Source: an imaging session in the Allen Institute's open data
# The task woke a bystander neuron: 21 cells in upper motor cortex during a brain-computer interface session

For 24 minutes, one neuron in a mouse's motor cortex controlled the animal's water supply. That neuron showed no clear change from its resting pace, bursting 2.7 times a minute against 2.5 before the task. Another cell in the same field, connected to no device, went from near silence to more than ten bursts a minute within seconds of the start.

When the water port arrived, some cells fired with the first lick, others joined when there was water to drink, and a third group fell silent. The aftermath lasted into the next trial. This session shows a patch of cortex that followed the consequences of one neuron's bursts in detail, with no lasting sign that it had gained control over those bursts.

## The circuit and the experiment

Layer 2/3 of motor cortex combines input from sensory cortex and thalamus and passes the result to the output neurons of layer 5. The cells described here lay 125 µm deep in primary motor cortex, near the top of layer 2/3, in a head-fixed male mouse about three months old. They made the calcium indicator GCaMP6s under a driver that targets excitatory neurons. The experimenter picked 21 cells, which were imaged 19 times a second, for 3.6 minutes at rest and then throughout the task. The mouse's earlier training is not recorded.

Activity is given as ΔF/F, the rise in fluorescence relative to baseline. A "burst" is a calcium transient of at least 1 ΔF/F, a doubling of brightness that probably reflects several spikes. Sparse single spikes would go uncounted.

Each trial began with the water port pulling away and a tone sounding. The further the chosen cell, the conditioned neuron, rose above a brightness threshold, the faster the port stepped toward the mouth. Nine steps within 10 seconds, about 6 mm, let the mouse lick for water. After a miss, the port stayed where it was for a pause of about five seconds. A blue light followed every trial, and the next trial waited until the neuron was below threshold. The mouse earned water on 42 of 100 completed trials.

The port also crept forward without the neuron. The rig almost always gave one step with the tone, and gave another after about three seconds of stillness. In addition, the threshold lay so close to baseline that measurement noise crossed it in about 6% of the neuron's quiet frames. On missed trials the port covered a median of six of the nine steps, and 93% of those steps came while the neuron was quiet. This made the feedback a poor guide to what the neuron was doing. It also revealed how other cells respond to the port's movement.

## 1. The task switched on a nearly silent cell

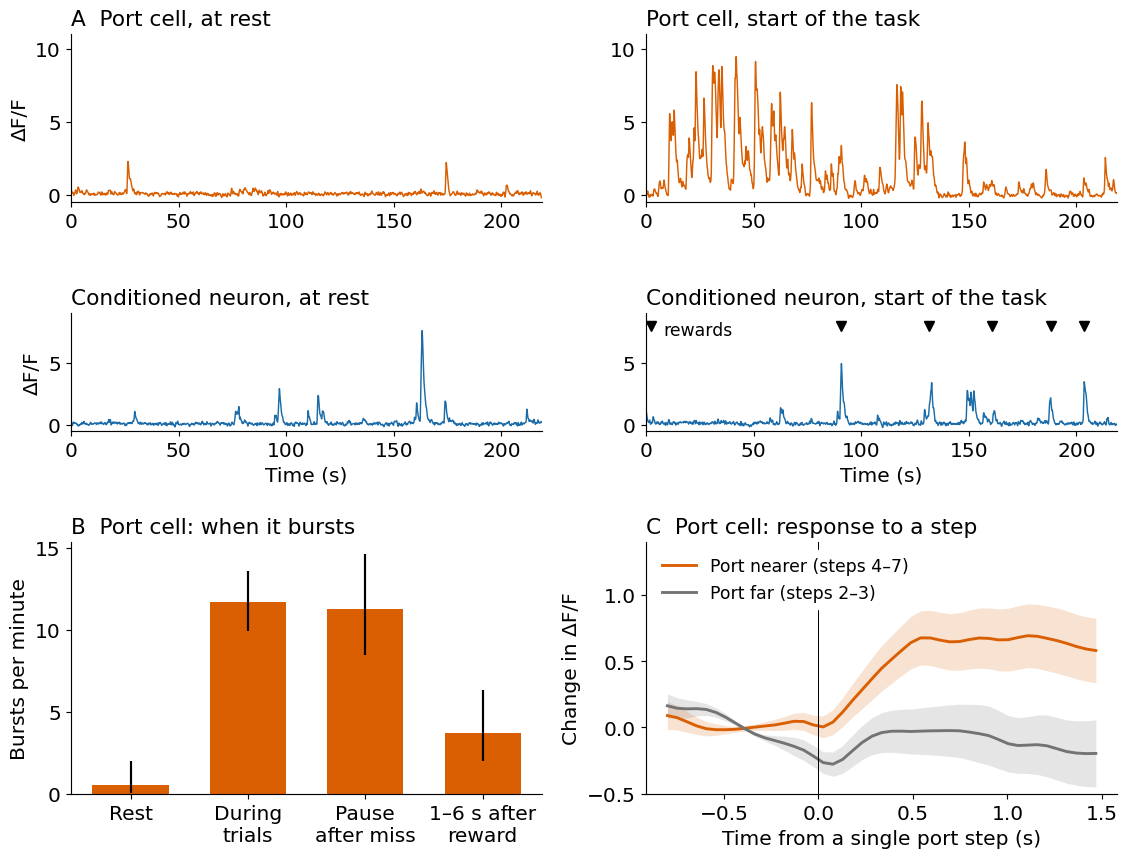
The most active cell in the task was one of the quieter ones at rest. I call it the port cell. It burst twice in the whole rest period and 250 times in the task, a rise from 0.5 to 10.4 bursts a minute (panels A and B; error bars are 95% intervals, and shaded bands are standard errors). It spent 1% of rest and 40% of the task at more than twice its baseline brightness. Several cells that responded to licking or water also woke from near silence, but none gained as much. The port cell's mean activity rose by 1.27 ΔF/F, compared with 0.52 for the next cell and 0.08 for the conditioned neuron.

The change needed no practice that day. Large bursts began about ten seconds into the task, and mean activity stayed between 1.3 and 1.5 ΔF/F in every fifth of the session. The cell burst as often in the pause after a miss, 11.2 times a minute, as during trials, 11.7. Drinking did interrupt it. From one to six seconds after a reward its rate fell to 3.7 a minute, although the port was then at its closest.

The cell had not simply drifted into focus. Its baseline brightness differed by only 10% between rest and task, its two resting bursts were clearly visible, and the average imaging depth barely moved.

So quick a switch suggests an existing input that the situation turns on. My guess is that the cell fires with something the mouse does while waiting for water, such as whisking toward the port, and stops doing while it drinks. A general rise in arousal fits less well, since drinking excited about half of the recorded cells while quieting this one.

## 2. The same cell registered single steps of the port

The port cell was the only one of the 21 with a reliable response to isolated steps. Of 172 steps taken while the conditioned neuron was quiet and the tongue was not touching the port, 17% were followed by a burst within half a second. Chance was 9% (p < 0.001 against time-shifted activity). The rig's own timed steps worked as well, at 16%. The pull-back of the port and the tone at the start of a trial had a similar effect after misses, with a burst on 21% of occasions.

The response was clearest once the port was nearer. Steps four to seven raised the cell's activity by about 0.6 ΔF/F, whereas steps two and three did little more than interrupt a decline (panel C above). The cell's burst rate also doubled over the approach, from 9 to 18 a minute. Each step briefly shook the signal, but the response built over half a second and then lingered, as a calcium transient does.

Port movement explains only part of this cell's activity. Most steps drew no burst, and the cell still burst about ten times a minute when the port had been still for more than two seconds. Noise crossings during the pause, which moved nothing, drew bursts at about the chance rate, though these 55 were too few to distinguish statistically from real steps.

Touch is a plausible source. In the published version of this task, a pole on the port lets the whiskers sense its approach (bioRxiv preprint, 2026, PMC12991118), though no pole is documented for this session. Whisker sensory cortex is known to project strongly to layers 2/3 and 5A of whisker motor cortex (eNeuro, 2023, PMC10167893). Sound, vibration or a small flinch could also explain the response.

## 3. The conditioned neuron earned water with no clear rise from its resting rate

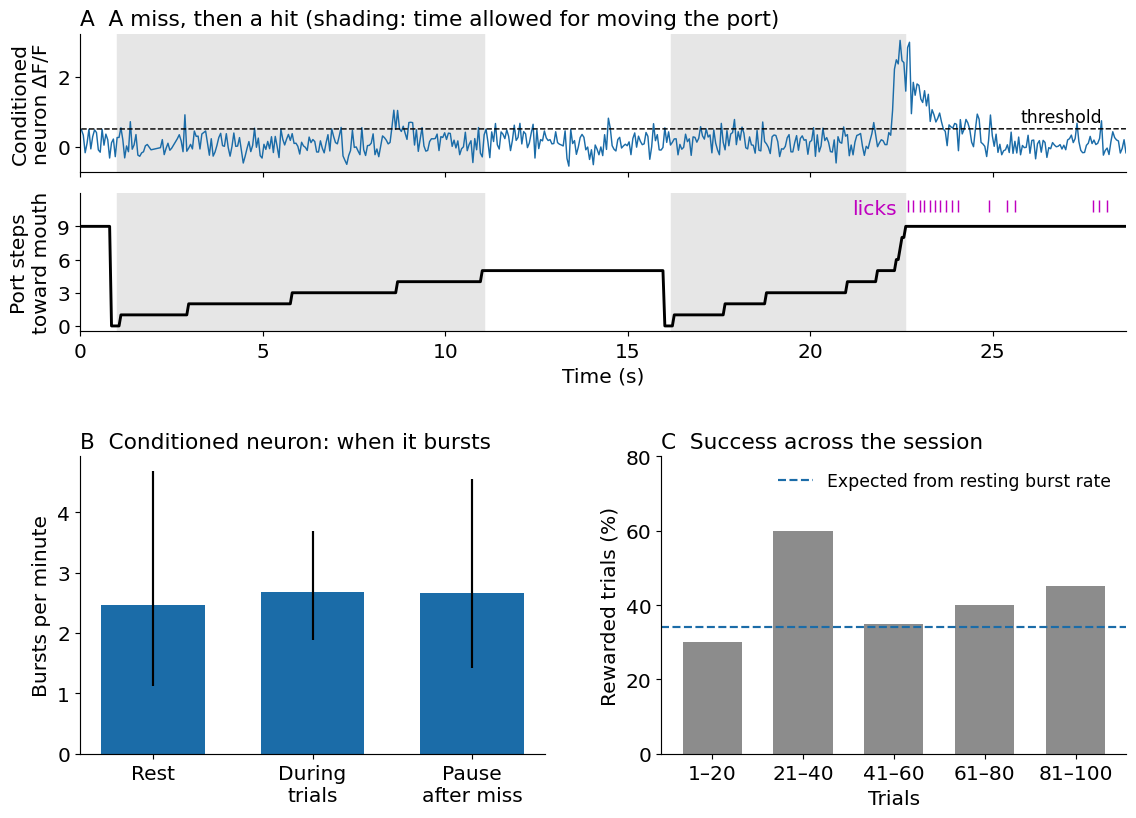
The conditioned neuron did decide most successes. It burst in the last 2.5 seconds before 34 of the 42 port arrivals, and the port covered about half its journey in the final second. Panel A shows the pattern: the port creeps partway, and one burst finishes the trip. The rewarded lick followed the start of the burst by a median of 0.8 seconds.

The neuron did not, however, reserve its bursts for times when they paid. It burst 2.7 times a minute during trials, 2.7 times a minute in the pause when bursts could not move the port, and 2.5 times a minute at rest (panel B). It did not respond to the tone. A cell bursting at random at that resting rate, with each burst enough to win, would succeed on about 34% of ten-second trials, not far from the 42% observed.

The resting estimate depends on only nine bursts, so the true ratio of trial rate to resting rate could lie anywhere from 0.5 to 2.6. Counting smaller transients gives 3.9 a minute in trials against 2.7 at rest, also within chance. This excludes anything like the port cell's change, but it does not exclude a doubling.

Two observations hint at more than chance, though neither is firm. First, success rose from 30% in the first twenty trials to 60% in the next twenty, as the neuron's rate climbed from fewer than 2 to 4.9 bursts a minute. Other work finds that mice improve over just these first forty trials, with the conditioned neuron's activity roughly doubling (PMC12991118). The experimenter lowered the threshold here and twice later, but this only offset a fading baseline. At the original threshold the same activity would still have won about 55% of trials 21–40. The gain in success was not significant (p = 0.11), however, and it faded to 40% over the last sixty trials (panel C), leaving no trend across the session.

Second, the neuron may have burst more readily when the port was close. It burst in 8 of 36 pauses in which the port had stalled at six steps or more, and in none of 22 in which it had stalled farther away. The difference falls within chance if the port's position is taken one second earlier, so a spell of raised excitability may simply have caused both.

The neuron was not simply a lick cell, since 57 bouts of renewed licking after rewards left it unmoved. No recorded cell reliably fired just ahead of its bursts, so their source remains unknown. Poor feedback may have hindered learning, because 61% of all port steps came while the neuron was quiet. One session cannot test that explanation.

## 4. Licking and drinking recruited different cells in turn

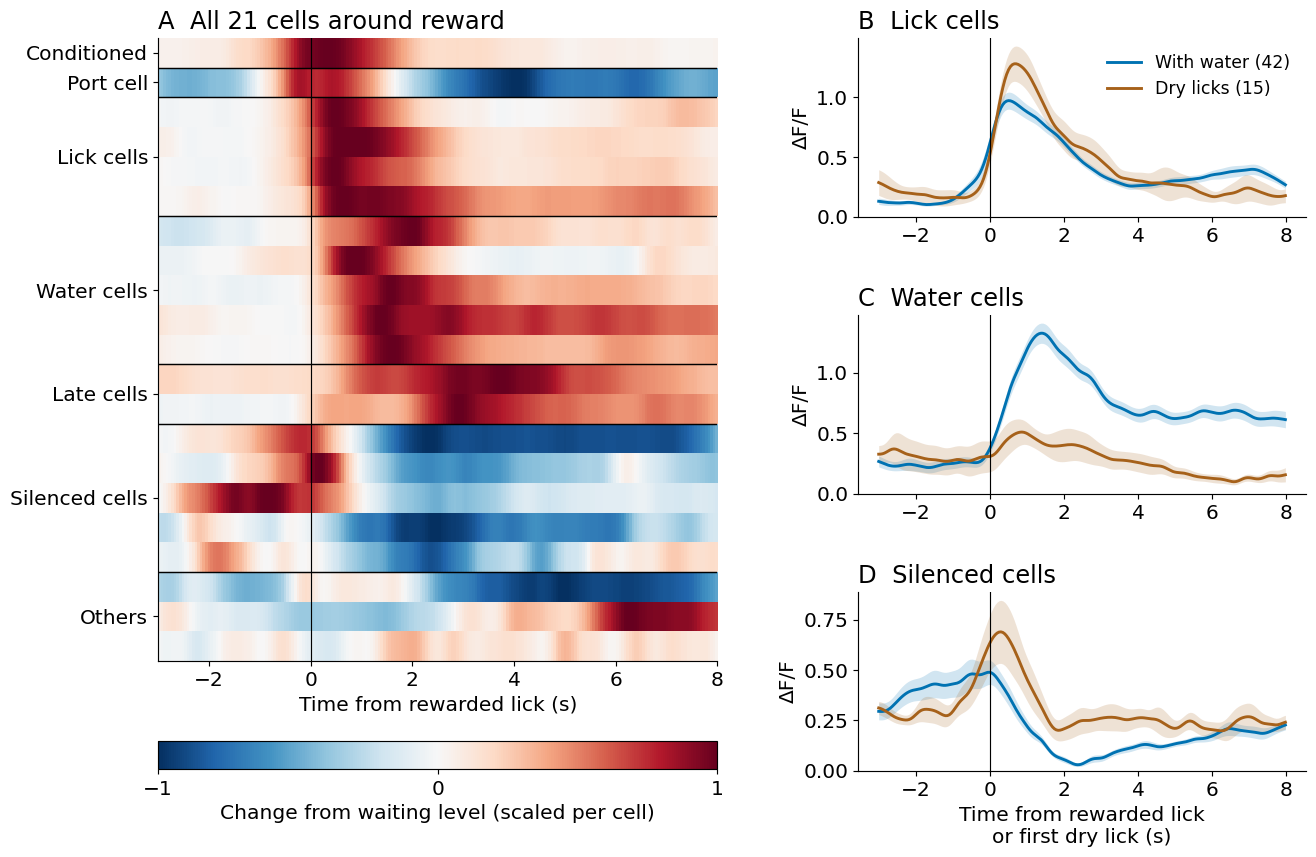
Thirteen of the 21 cells became more active around reward, in an order that was similar on odd and even rewards (panel A). The conditioned neuron and the port cell rose first, as the port rushed in. Four "lick cells" reached half their peak within 0.2 seconds of the rewarded lick. Five "water cells" followed at 0.2 to 0.8 seconds. Two late cells peaked at about three and four seconds, after the main bout of licking, which lasted two seconds.

The creeping port made it possible to separate licking from drinking. On 15 occasions the mouse reached a port that was still one to three steps short, and got nothing. The lick cells responded as strongly to these dry bouts as to rewarded ones, rising by 0.79 against 0.69 ΔF/F (panel B). One of them responded about twice as strongly to dry bouts, perhaps because the tongue had to stretch farther. Another preferred rewarded bouts.

The water cells rose by 0.87 ΔF/F with water and less than 0.2 without it (panel C), and the difference held in each of the five (p < 0.05). Dry bouts were shorter, with a median of three contacts in two seconds against ten. Yet even the six longest dry bouts, of four to eight contacts, raised the water cells by only about 0.2.

The early group therefore probably follows the act of reaching with the tongue, or the face and body movements that accompany it. The later group follows something that comes with water: taste, swallowing, sustained rhythmic licking or a reward signal itself.

The brain shifted sideways by 1 to 2 µm during licking, which could distort the signals. Nine of the 13 responses remained strong after allowing for movement, measured about once a second, as did the delayed peaks of the two late cells. The brief responses of the port cell and of one lick cell could not be separated from movement. The lick cells also resembled one another closely, with correlations up to 0.7, and may share some light from surrounding fibers.

## 5. Drinking silenced five cells that were active during the wait

Five further cells burst intermittently while the mouse waited, then almost stopped when it drank (panel D above). Between 0.5 and 4.5 seconds after the 42 rewards they produced 8 bursts in total, where their waiting rates predict 36. Their mean fluorescence reached its floor at about 2.5 seconds and recovered over several more.

This was not an accident of selection. Cells identified as suppressed on half of the rewards, a set that included the port cell, fell to about a third of their usual activity on the other half. The suppression also survived allowance for brain movement.

Dry licking did not silence the group. From 1.5 to 4 seconds after contact the five cells averaged 0.23 ΔF/F without water and 0.06 with it. The cells differed, however. One fired vigorously at the start of dry bouts, while another fell just as low without water as with it.

Local inhibition is one possible mechanism, since in motor cortex incoming excitation also recruits inhibitory interneurons (PMC10167893). The interneurons known to prefer reward there, those expressing the peptide VIP, mainly inhibit other interneurons and so release excitatory cells (Frontiers in Neural Circuits, 2023, PMC10237295). They would better explain the excited cells. The silenced cells might instead lose their drive when the mouse stops searching and settles to drink. No interneurons were identified here.

## 6. The aftermath of a reward lasted about ten seconds

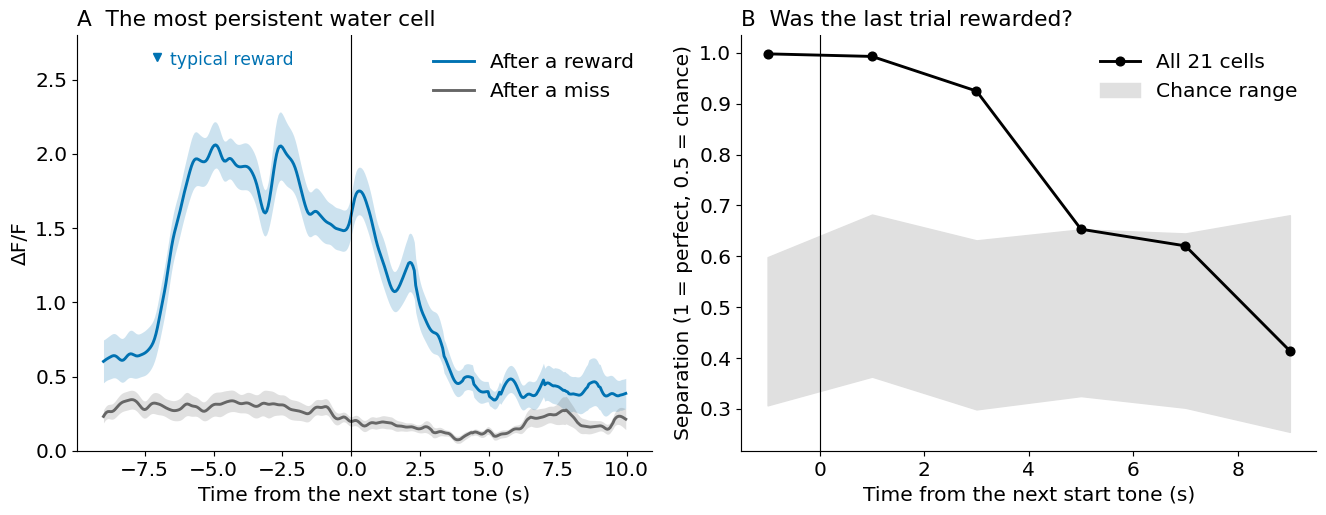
One water cell stayed active long after the main bout of licking. In the two seconds before the next tone, which came about seven seconds after reward, it averaged 1.58 ΔF/F following a reward and 0.25 following a miss (panel A). The slow indicator cannot account for this, because the cell's individual transients fell by half in 0.9 seconds. The cell kept producing new bursts. Six to ten seconds after reward, at least a second from any tongue contact, it burst 9.4 times a minute. More than thirty seconds after reward it burst only about once a minute.

The population therefore began each trial in a state that depended on the previous outcome. On held-out trials, the 21 cells distinguished a previous reward from a previous miss almost perfectly in the first two seconds after the tone, scoring 0.99 on a scale where 0.5 is chance (panel B). The score was 0.92 in the next two seconds, but this was mostly lingering fluorescence, and it fell to about 0.6 once the indicator's decay was allowed for.

Behavior carried nearly the same information. The mouse licked in the last three seconds before the tone after 37 of 42 rewards but only 2 of 58 misses, and licking alone scored 0.94.

The aftermath had no detectable bearing on what happened next. Activity before the tone did not predict the coming outcome, scoring 0.54. Success followed 48% of rewards and 37% of misses, a difference within chance (p = 0.31).

Other work on this task describes activity that rises after reward and lasts until the next trial, and links it to preparation and to changes in local connections (PMC12991118). The similar pattern here could be a memory held by recurrent circuits. The simpler reading is that it followed the mouth, since the mouse was still licking, the persistent cell fired with renewed licking, and movements that missed the port went undetected.

## 7. Neither the tone nor a light between trials stirred the population

Apart from the port cell's modest response, no cell was reliably excited by the start of a trial. That may be one reason the conditioned neuron's bursts were not timed to trials, although 21 hand-picked cells could easily miss a population that responds to the tone.

The blue light came on about 2.3 seconds after a reward, or immediately after a miss, and lasted a median of 2.5 seconds. The protocol calls it photostimulation, and the mouse had received an unidentified virus, but the light's strength and target are not documented. The signals dimmed by 2 to 3% at its onset and recovered abruptly when it ended, which suggests an effect on the instrument. On missed trials, where drinking could not confuse matters, no cell was reliably excited by its onset or its end, though one of the silenced cells dipped slightly. Together the 21 cells burst 48 times a minute both just before the light and during it.

The light does not explain the silenced cells, which quieted before it came on. During the light they averaged 0.28 ΔF/F after misses, close to their waiting level of 0.31, and 0.07 after rewards. Because no trial lacked the light, a slower effect on learning cannot be excluded.

## What this session shows

In this mouse, upper motor cortex passed through waiting, reaching, drinking and a slow aftermath, with a different mix of cells active in each. The largest change from rest belonged to a cell with no control over reward, and it appeared too quickly to have been learned that day. The conditioned neuron's bursts set the reward sequence going dozens of times without any clear, lasting rise in their rate.

The cell counts describe a small, selected sample and are not estimates for the cortex as a whole. Whisking, limb movements and pupil size were not available, and the mouse sat in a tube with no running wheel. The links to touch, swallowing and inhibition are therefore hypotheses.

